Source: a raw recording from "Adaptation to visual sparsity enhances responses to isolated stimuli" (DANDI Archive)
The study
The authors image genetically targeted neurons of the motion-vision pathways in the optic lobe of living, head-fixed Drosophila by two-photon microscopy while the fly views light and dark patterns. They ask how these neurons adapt to stimulus sparsity, that is, whether contrast changes are rare and isolated or dense.

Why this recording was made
It is one of many, covering several cell types of the ON (brightening) and OFF (darkening) pathways; it was not chosen for what it shows and may be uneventful. Here Mi1 neurons, ON-pathway medulla cells, express GCaMP6f (brighter = more calcium) in a 2-7-day-old female (listed genotype +;UASGC6f;R19F01). One plane. Top: fluorescence. Bottom: change from each pixel's median in this clip (grey none, white brighter, black dimmer). First minute of 8 min; four raw frames averaged per frame, about 0.31 s apart at the stated 13 frames/s (the file also lists 3). Stimuli and their times are not recorded; scale unknown. Background was subtracted per frame and images smoothed; we corrected no motion or bleaching. Speckle is photon noise; paired black and white edges may be tissue motion, faint stripes stray stimulus light. The view may be rotated or mirrored.

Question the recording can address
Does Mi1 calcium signal change during this minute, and if so when, where and in which direction?

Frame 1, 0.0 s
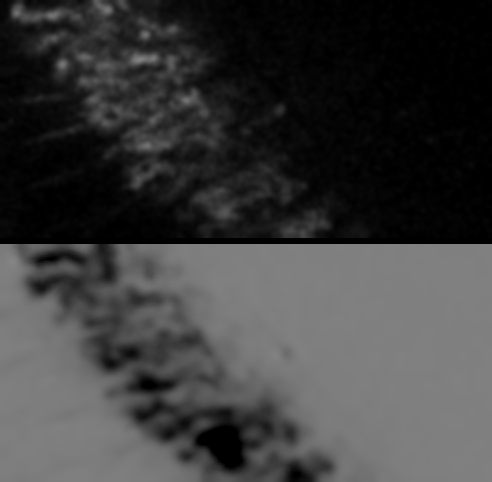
Mi1 neurons repeat once per column across the fly's medulla, each reporting brightness changes at one small patch of visual space. In other work, photoreceptors release histamine in light and inhibit L1, which then releases less glutamate. Mi1 depolarises to brightening because chloride channels invert L1's signal: GluClα is essential in the circuit and GABA receptors contribute, but the job is shared between synapses, since removing GluClα from Mi1 alone spares its ON response (PMC6845231). Calcium then enters, and Mi1, which appears cholinergic, drives direction-selective T4 cells (PMC5435463). GCaMP6f reports that calcium with some lag. The experiment asks whether this signal rescales when contrast changes are rare or dense.

Here the Mi1 arbors of many neighbouring columns form an oblique band of neuropil, patchy where branches and terminals cluster. Thin processes leave one side, probably neurites linking the arbors to other layers or to cell bodies; which medulla layer this is cannot be told.

The arbors start at low signal: the band averages about 40% of its median for the minute, and a cluster near one end is lowest, at about a fifth. The cells may be at rest or viewing darkness, but a shift in focus or incomplete illumination at the very start could also dim them, and one frame cannot decide.

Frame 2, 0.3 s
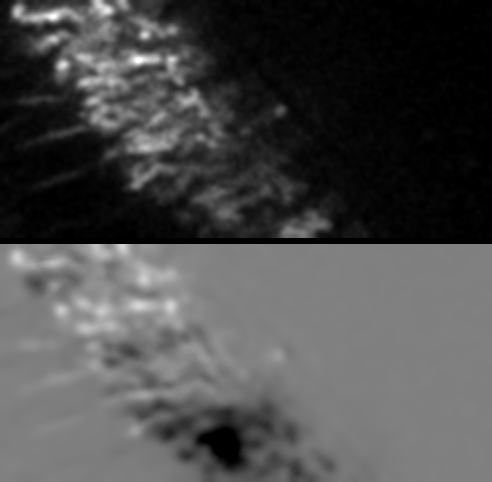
Mi1 arbors in many neighbouring columns brighten about twofold within a third of a second. The thick branches and middle columns rise 2.3- to 2.6-fold, the neurites beside the band double, and the cluster near the other end also rises by half, though it stays at only about a third of its median.

A widespread brightening, relieving Mi1 of L1-driven inhibition, or the fly's response to the laser or screen switching on could contribute. However, a step shared by arbors and neurites at the very first moment suggests illumination or scanning settling. Tm2 and L3 cells in other flies also step up by 20-40% at this same moment of their recordings, which points to something common to recording start rather than an ON response alone.

Light-dark pairs now appear along the branches, so the tissue probably sits slightly away from its usual position. A different focal plane may explain why the cluster remains so dark.

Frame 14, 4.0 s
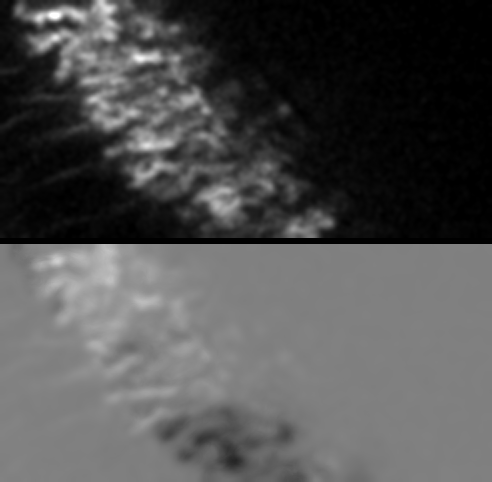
The Mi1 arbors' first rise was brief: by 0.9 s most of the band had fallen back below its median. GCaMP6f signal then climbed slowly over the next three seconds, passing the median toward the thick-branch end by about 2.8 s. The lagging cluster joined in last, its deficit shrinking mainly after 2.2 s, though it is still about 30% below its median.

The slow climb is unlike a single Mi1 response to a flash. Gradual loss of L1-driven inhibition as the fly adapts to the laser or screen is possible, but a second Mi1 fly, also recorded from its start, loses signal over these same seconds, so adaptation to a shared start is a weak explanation.

Tissue settling fits better. The branches lie slightly off their usual position and drift back toward it during the climb, and the cluster's branch pattern differs from its usual one, as when a neighbouring plane is imaged. Some calcium rise could still be superimposed.

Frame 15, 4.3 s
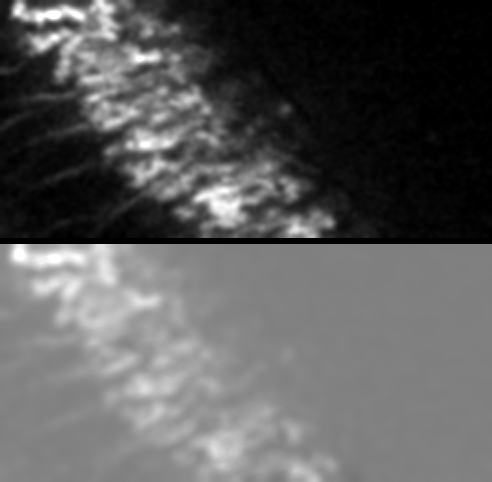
Mi1 arbors along the whole imaged band brighten together within a third of a second, by about a third on average, including the lagging cluster, which jumps from well below its median to clearly above it. So those columns can reach the same state as their neighbours, and gradual adaptation cannot explain so abrupt a step.

Widespread ON drive is the best explanation: with light increasing over many columns, L1 would release less glutamate, and Mi1 cells would depolarise and take up calcium almost together. GCaMP6f can rise this fast. A second Mi1 fly brightens nearly twofold at this same moment, which independent movements of two animals would hardly produce, so a shared stimulus probably drives both.

Movement adds to it here. The branches at the thick-branch end and in the middle keep their pattern as they brighten, whereas the cluster changes from an unusual pattern to its usual one and a neurite appears beside it. Part of the cluster's exceptionally large jump is therefore probably refocusing.

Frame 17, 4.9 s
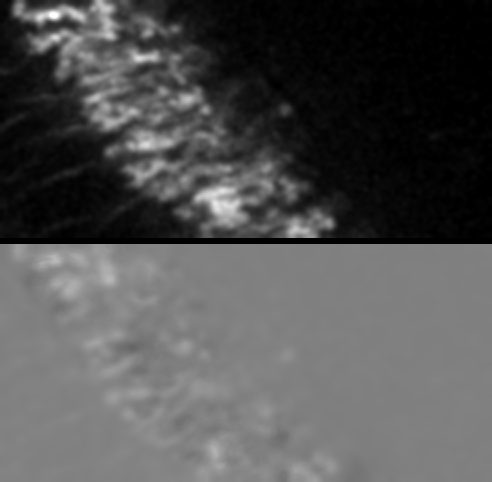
Mi1 arbors across the imaged columns lose calcium together, ending a rise that lasted well under a second. GCaMP6f signal eases only slightly by 4.6 s, then drops within the next 0.3 s to near the median along most of the band. As light fell, L1 would resume releasing glutamate and end Mi1 excitation while calcium was pumped out. A self-limiting response to a lasting brightening is also possible: in other work Mi1 calcium after an ON step sinks to a plateau within about 2 s (PMC6845231), though the fall here is quicker.

The same branches and neurites remain recognisable as they dim, without shifting, which favours a calcium transient over refocusing. The second Mi1 fly also peaks at 4.3 s and drops by 4.9 s, so rise and fall both appear timed by the stimulus.

The formerly lagging cluster stays at about its median instead of returning to its early deficit, so its recovery was probably partly tissue settling, with this transient on top.

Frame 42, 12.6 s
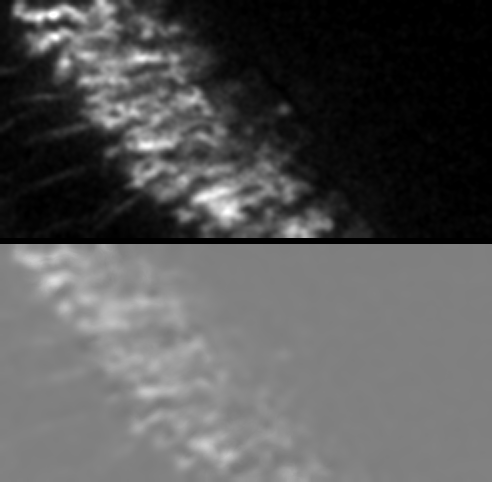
Mi1 arbors regain calcium across the imaged columns after a brief trough and then hold it. GCaMP6f signal bottoms near 5.2 s, climbs from 5.5 s, and peaks at about 7.4 s, roughly 40% above the trough and strongest in the thick branches. It then stays about a third above the minute's median until easing toward 12.6 s. The columns near the opposite end are last to leave the trough, reaching their median only at about 6.2 s.

Renewed ON drive, relieving Mi1 of L1-driven inhibition, fits the peak: the second Mi1 fly, after a deeper trough, also peaks at 7.4 s. Its calcium then falls back within about a second, whereas here most of the elevation persists. The peak is therefore probably visual, while the long plateau is not clearly so; a tonic difference in drive, focus or resting calcium could sustain it.

Most branches stay recognisable, favouring calcium over wholesale refocusing. Bleaching could slightly inflate these early values, but not their ups and downs.

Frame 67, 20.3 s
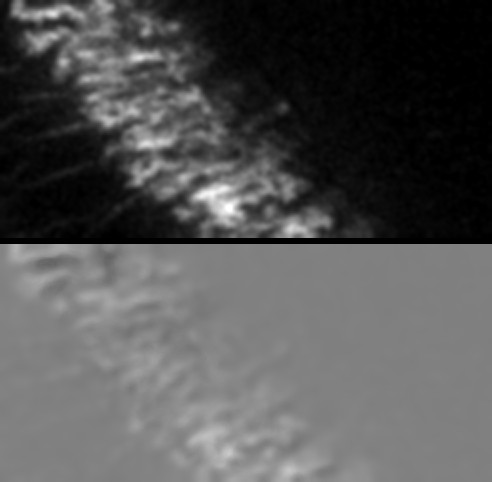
Mi1 columns respond twice in this interval, on top of a slow loss of the earlier elevation. At 12.9 s the middle columns and the cluster side rise slightly, followed at 13.2 s by the thick-branch end. At 19.7 s the order is reversed: the thick branches jump by about 60% while the cluster is unchanged, and the cluster rises by about a quarter at 20.0 s as the thick branches already fall. The modest elevation at 20.3 s is the tail of that second response.

Because neighbouring columns view neighbouring points, a brightening that moved across the visual field, first one way and then the other, would excite Mi1 cells in such sequences. The second Mi1 fly responds near both times, with the same reversal of order at 13.2-13.5 s relative to 7.4 s, which makes stimulus drive much more likely than tissue motion.

Movement is separate. From about 16.0 to 18.8 s the whole band shifts sideways, lining branches with light-dark pairs, probably because the fly moved or strained. The gradual decline from about 14 s is therefore uncertain; calcium loss and displacement may both contribute.

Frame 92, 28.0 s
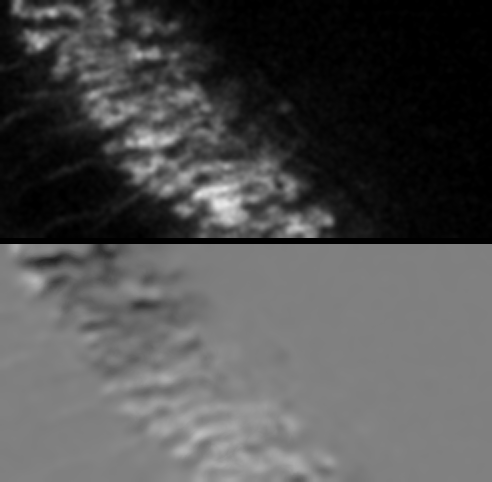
Mi1 columns across the imaged array respond again at 25.2-25.5 s, now from the cluster side. The middle columns and the cluster side rise first, at 25.2 s, and the thick branches follow at 25.5 s, jumping by about two thirds; all decay over the next second or so. A second Mi1 fly rises at 25.5-25.8 s, also from that side, so a bright feature crossing the visual field probably releases successive Mi1 cells from L1-driven inhibition. Its direction is opposite to that at 19.7-20.0 s.

Under this response lies a slower split: columns around the bright cluster stay above their median, while from about 21.5 s the middle and thick-branch columns sink below it, the thick branches by about a third at 24 s. They return to low values after the response. Sustained local darkness could hold them low, but the thick branches' pattern also changes during the decline. A tilted focal plane is at least as likely.

By 28.0 s, light-dark pairs line many branches, so movement obscures how much of that last pattern is calcium.

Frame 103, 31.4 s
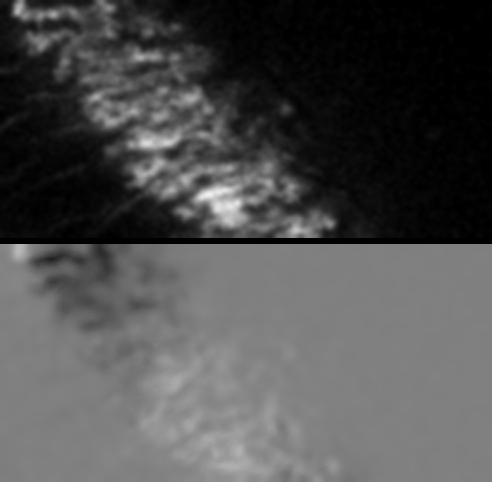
The Mi1 array stays split for more than three seconds: columns around the bright cluster hold calcium signal above their median, while those toward the thick-branch end stay below it, with no band-wide rise or fall. The division survives as light-dark pairing along branches weakens at 28.6 and 29.5 s, so the sideways displacement at 28.0 s cannot alone explain it. Sustained regional darkness, keeping L1 glutamate release high over those columns only, would fit.

A tilted focal plane looks at least as likely. By 31.4 s, the raised region favours the side of the band away from the neurites, where faint processes become clearer, while the neurite side is near its median. That cuts across the band's depth rather than separating whole columns.

The thick branches are dimmest at about 31.1 s, near half their median. At 31.4 s their extreme tip brightens by about 70% while the rest recovers only slightly. The columns there may be the first to meet a new brightening; a small displacement at the same moment could also contribute.

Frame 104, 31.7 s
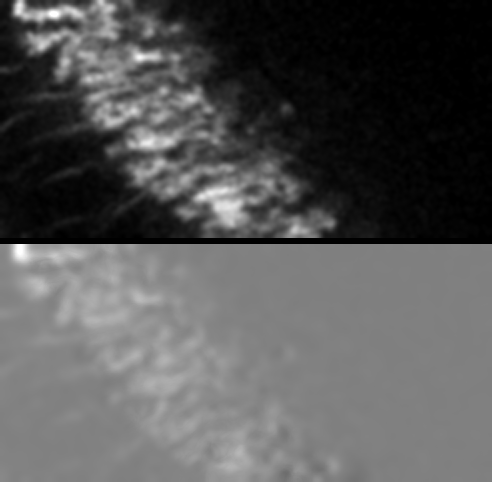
The Mi1 columns from the middle of the band to the thick-branch end gain calcium signal together within a third of a second, interrupting the split that had lasted more than three seconds. The thick-branch columns nearly double, the middle rises by 10-30%, and columns around the bright cluster, already raised, do not change. The tip of the thick branches had begun to rise a frame earlier.

A brightening reaching that part of visual space first would do this, cutting L1's glutamate release there and freeing Mi1 to depolarise. This is the third sharp response at about 6 s spacing, after 19.7 and 25.5 s, and a second Mi1 fly responds at the same moment, also from the thick-branch end. Such regularity across animals points to the stimulus.

The thick branches keep their outlines as they brighten, with few dark partners, as expected for calcium. The neurites beside the band brighten by nearly half, probably because calcium rises along the cells. A small shift of the tissue back toward its usual position may sharpen both.

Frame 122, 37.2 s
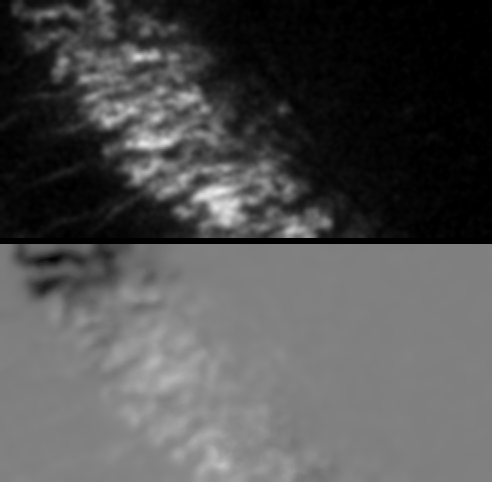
The Mi1 response fades from the thick-branch end while the cluster side completes its own small rise at 32.0 s, one frame behind. The thick branches lose most of their gain within 0.9 s, the time course of a calcium transient clearing as L1-driven inhibition returns. They then sink to about half their median, the deficit spreading toward the middle on the neurite side by 33.5-34.5 s before retreating, while the middle columns stay raised.

That lasting deficit is harder to read. Local darkness could hold those Mi1 cells inhibited, but the band is displaced slightly along the same interval, nearby neurites fade and the opposite tip dips for a while. A local tilt probably contributes at least as much.

At 37.2 s the middle and cluster columns rise together by about 10-20%, while the thick branches remain at half their median. This probably begins another visual response, about 5.5 s after the last one and now starting from the cluster side. The second Mi1 fly also begins to respond there at this moment.

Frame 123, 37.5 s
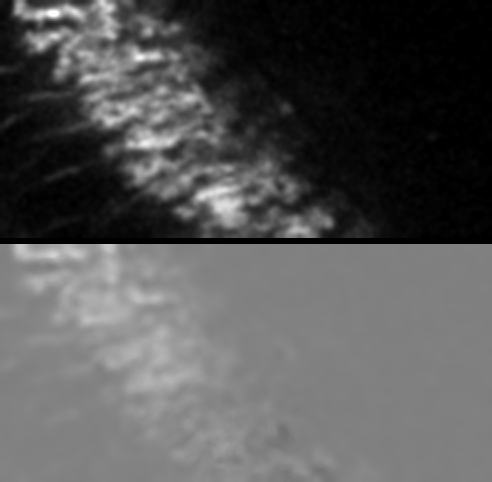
The Mi1 arbors at the thick-branch end more than double their GCaMP6f signal within a third of a second, going from about half their median to above it and joining the middle columns, which stay raised. The columns around the bright cluster, which rose one frame earlier, already ease to only slightly above median.

A bright feature sweeping from the cluster side toward the thick-branch side would relieve L1-driven inhibition in just this order, exciting one group of Mi1 cells as another loses drive. The sweep runs opposite to the one at 31.7 s, and a second Mi1 fly shows the same reversed order at the same moment. Stimulus-driven calcium is therefore the best reading.

Neurite segments sharpen near the thick branches while others nearer the cluster fade. That exchange could follow the calcium wave along the array, since each neurite probably belongs to cells in its own columns. The tissue also returns slightly toward its usual position, so refocusing may exaggerate the size of the jump.

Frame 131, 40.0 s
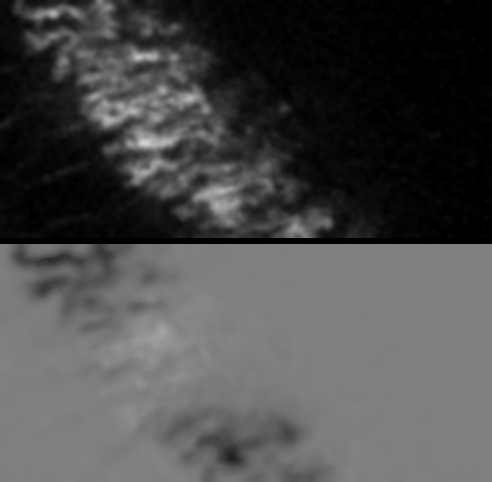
The Mi1 columns lose the calcium they gained in this sweep, in the order they gained it. Those around the bright cluster decline first, slipping below median by 38.5 s. The thick-branch end peaks at 37.5-37.8 s, eases back to its median by about 39 s, then drops a further third by 40.0 s. The middle columns return to near their median.

The first part fits calcium clearing once the bright feature has passed and L1's glutamate again restrains Mi1: the thick branches shed their evoked signal over about a second and a half. What follows exceeds simple recovery, because both ends continue to sink below their medians.

That later loss is probably partly movement. Light-dark pairs line branches at 38.8 and 39.7 s, and by 40.0 s the neurites have faded. The cluster's loss keeps its shape and has few bright partners, so falling resting calcium or a change of focus are both possible; a tilt pivoting near the middle could defocus both ends.

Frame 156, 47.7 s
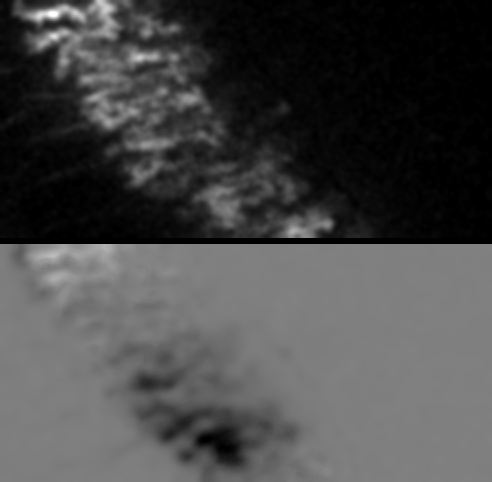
Mi1 columns respond sharply again at 44.0-44.3 s, starting at the thick-branch end. The thick branches jump by more than 60% at 44.0 s, the adjoining and middle columns peak by 44.3 s, and the cluster side rises last and only partly; most of the gain is gone by 44.9 s. The sweep reverses the order seen at 37.2-37.5 s, as if a bright feature crossed the visual field the other way, freeing successive Mi1 cells from L1-driven inhibition. A second Mi1 fly responds at 44.0 s too.

Around this response the array changes slowly. Columns around the bright cluster sink to about half their median, and by 46.5-47.7 s the loss has spread into adjoining middle columns. The thick branches are below median until 43.7 s, near or above it afterward.

A decline lasting about nine seconds is too slow for calcium clearance after a single drop in drive; it would need steadily falling input. Slow focal drift or tilt fits at least as well, since the cluster's branch pattern drifts from its usual one. The extreme tip beyond the cluster recovers to near median, so a simple end-to-end tilt or uniform bleaching does not explain everything.

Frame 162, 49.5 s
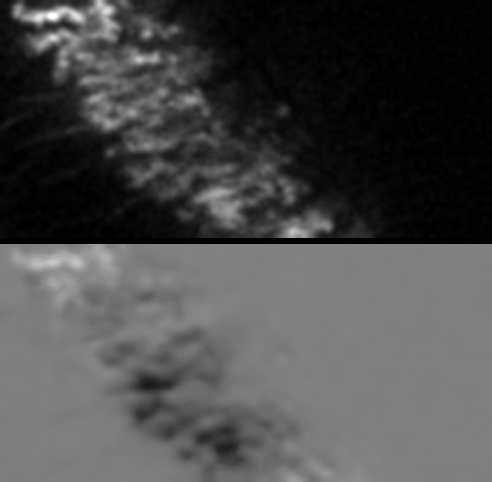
The Mi1 array keeps low GCaMP6f signal from the middle columns to the bright cluster, and then begins another quick response. By 48.0 s the deficit reaches further into the middle columns, with light-dark pairs along their branches and the thick branches. This pattern barely changes until 49.2 s, as expected if the tissue slipped to a new position and stayed there.

At 49.5 s the cluster gains about half again its low signal within a third of a second, the thick branches brighten by nearly a fifth, and the tip beyond the cluster reaches its median, while the middle columns change least. A brightening that entered the viewed field mainly from the cluster side would free those Mi1 cells from L1-driven inhibition. The moment is about 5.5 s after the last response, and the second Mi1 fly is rising too, so visual drive is likely.

The tissue also moves part of the way back toward its usual position in this step. Refocusing may therefore add to the cluster's recovery and probably to the early rise at the thick-branch end.

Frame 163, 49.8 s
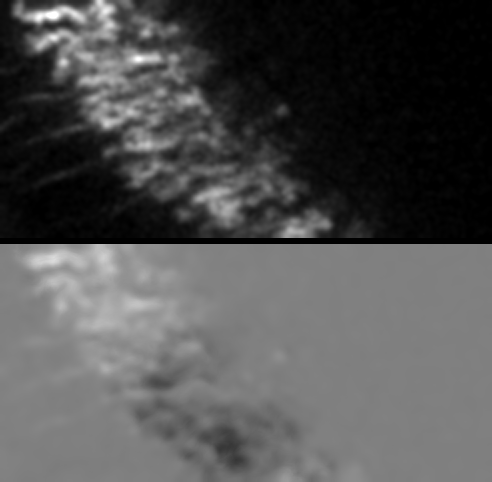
The Mi1 columns from the thick-branch end into the middle gain GCaMP6f signal together within a third of a second, the middle columns by about a third to a half, reaching or passing their median nearest the thick branches. The columns around the bright cluster, which rose a frame earlier, recover only slightly further and stay about a quarter below median.

A brightening that moves from the cluster side toward the thick branches would reduce L1's glutamate release onto these columns next. The branches keep their outlines, few gain dark partners, and the rise also fills the spaces between them, as calcium in unresolved fine processes would. The neurites beside the brightening columns intensify along nearly the same paths. With a second Mi1 fly responding at this time as well, stimulus-driven calcium is the likelier cause.

The middle columns' deficit becomes shallower but survives near the cluster, so whatever lowers them is not removed by the response. The outermost thick branch eases at its tip, so some displacement probably remains.

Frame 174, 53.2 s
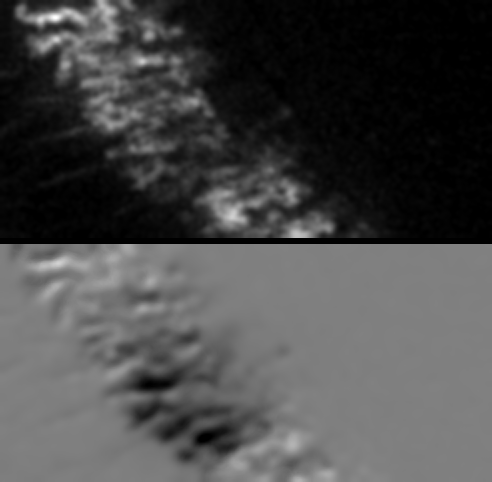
Mi1 calcium falls first in the middle columns and last at the thick-branch end. The middle columns lose most of their gain by 50.5 s, whereas the thick branches peak only at 50.2 s, about 40-50% above median, and ease back to it by about 52.3 s. That staggered rise and fall is what a bright feature passing from the cluster side to the thick-branch side would leave, with L1's glutamate restraining each group of Mi1 cells again after it passes.

The lasting deficit then returns: low signal deepens from the middle toward the bright cluster until about 51.7 s. Light-dark pairs are back along the branches by 50.5 s, and the tissue moves progressively off its usual position, farthest near 53.2 s. Displacement or a changed plane therefore probably maintains part of this low state.

Between 52.6 and 53.2 s the columns beyond the cluster's core rise to around their median while the core stays about 30% below and the middle columns at half. This coincides with that displacement, so it is a poor guide to visual drive.

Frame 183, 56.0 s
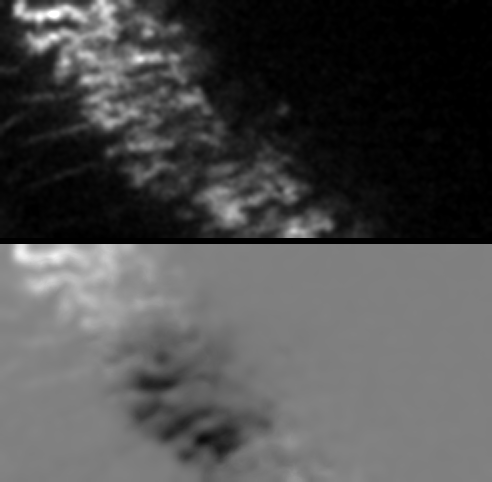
The Mi1 columns stay divided for about two seconds, then those at the thick-branch end gain GCaMP6f signal abruptly. Until 55.4 s the middle columns remain at about half their median and the modest gains at the thick-branch end wane. At 55.7 s only the extreme tip of the thick branches rises; by 56.0 s the thick branches jump by about half, with the gain spreading toward the middle, while the cluster's core is unchanged, about a third below median.

This is a local Mi1 response beginning at one end of the array, as at 31.7 and 44.0 s and again about 6 s after the last. A bright feature entering the visual field there would cut L1's glutamate onto the end columns first. A second Mi1 fly responds at the same moment from the same end, and the neurites brighten with the arbors.

The light-dark pairs along these branches vanish in the same step, so the tissue also returned toward its usual position, perhaps because the fly moved to the stimulus. That may enlarge the jump but does not explain its timing.

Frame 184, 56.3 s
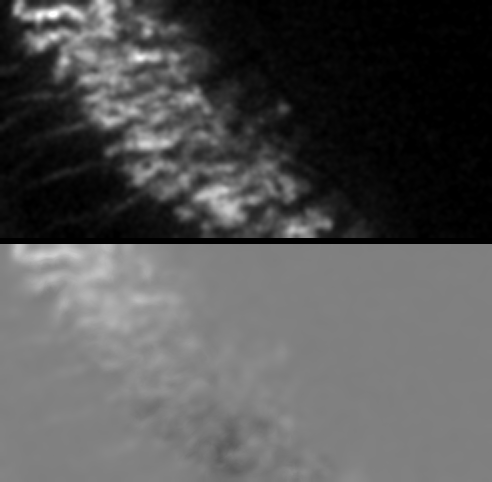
The Mi1 columns in the middle of the band regain GCaMP6f signal within a third of a second, from about 60% of their median to near it, about 0.3 s after those at the thick-branch end. The cluster side rises with them, leaving only a shallow deficit around its core, while the thick branches already ease.

A bright feature moving across the viewed field would relieve these columns of L1-driven inhibition one group after another, and this is the order in which they rise. A second Mi1 fly shows the same progression over the same two frames, so the travelling rise is best read as calcium driven by the stimulus.

Refocusing adds to it. Gaps among the middle branches fill in, a neurite appears beside the cluster, much as at 4.3 s, and the middle and cluster branches switch toward their usual pattern as the tissue returns to its usual position. How much of the middle columns' large step is calcium therefore cannot be separated here, although its place in the sequence is visual.

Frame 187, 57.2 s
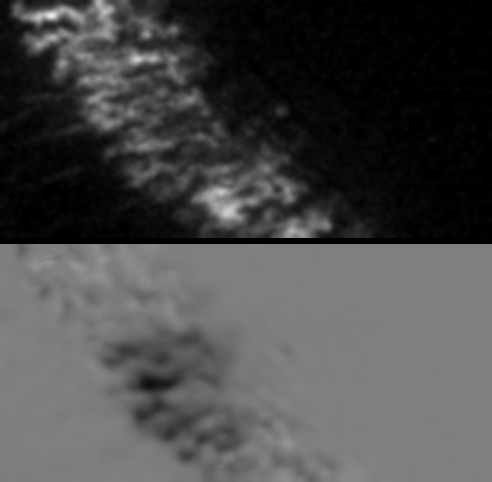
The Mi1 columns in the middle of the band lose the GCaMP6f signal they had just regained. About half of the drop comes by 56.6 s and most by 56.9 s, then the deficit deepens more slowly to 57.2 s, darkest along one middle branch. The thick-branch end sheds its gain over the same interval but only settles near its median, and the core of the bright cluster stays about a fifth below its own. So the rise lasted about a second or less.

An ON response ending as L1's glutamate restrains Mi1 again fits: a fast fall that slows resembles calcium clearance as GCaMP6f reports it, and a second Mi1 fly falls over the same second.

The middle deficit returns where it lay before 56.0 s, with few bright partners, and the neurite beside the cluster vanishes. The evoked transient therefore rides on a persistent low state, probably a tilt or focal offset that was briefly relieved, though lasting local inhibition remains possible.

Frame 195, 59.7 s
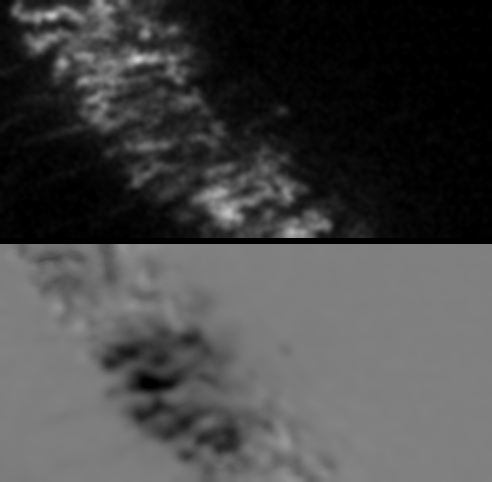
The Mi1 columns in the middle of the band stay at low GCaMP6f signal to the end of the minute. Their deficit deepens by about 58.2 s, including the edge of the bright cluster facing them, then holds almost unchanged to 59.7 s, at about 40-55% of median. The thick branches brighten slightly at 57.5 s and fade over the next two seconds to below median.

That small gain comes with light-dark pairs along neighbouring branches and a shift of the tissue, so displacement probably explains it. The middle deficit keeps its pattern throughout. Lasting darkness over those columns could hold calcium low, but a settled focal offset fits at least as well; uniform bleaching would not spare both ends.

Mi1 signal thus shows two kinds of change in this minute. Sharp rises recur about every 6 s, sweep along the columns in alternating order and coincide with those of a second Mi1 fly, so they are very probably visual responses. The slow regional highs and lows lack such agreement and cannot be confidently assigned to vision.

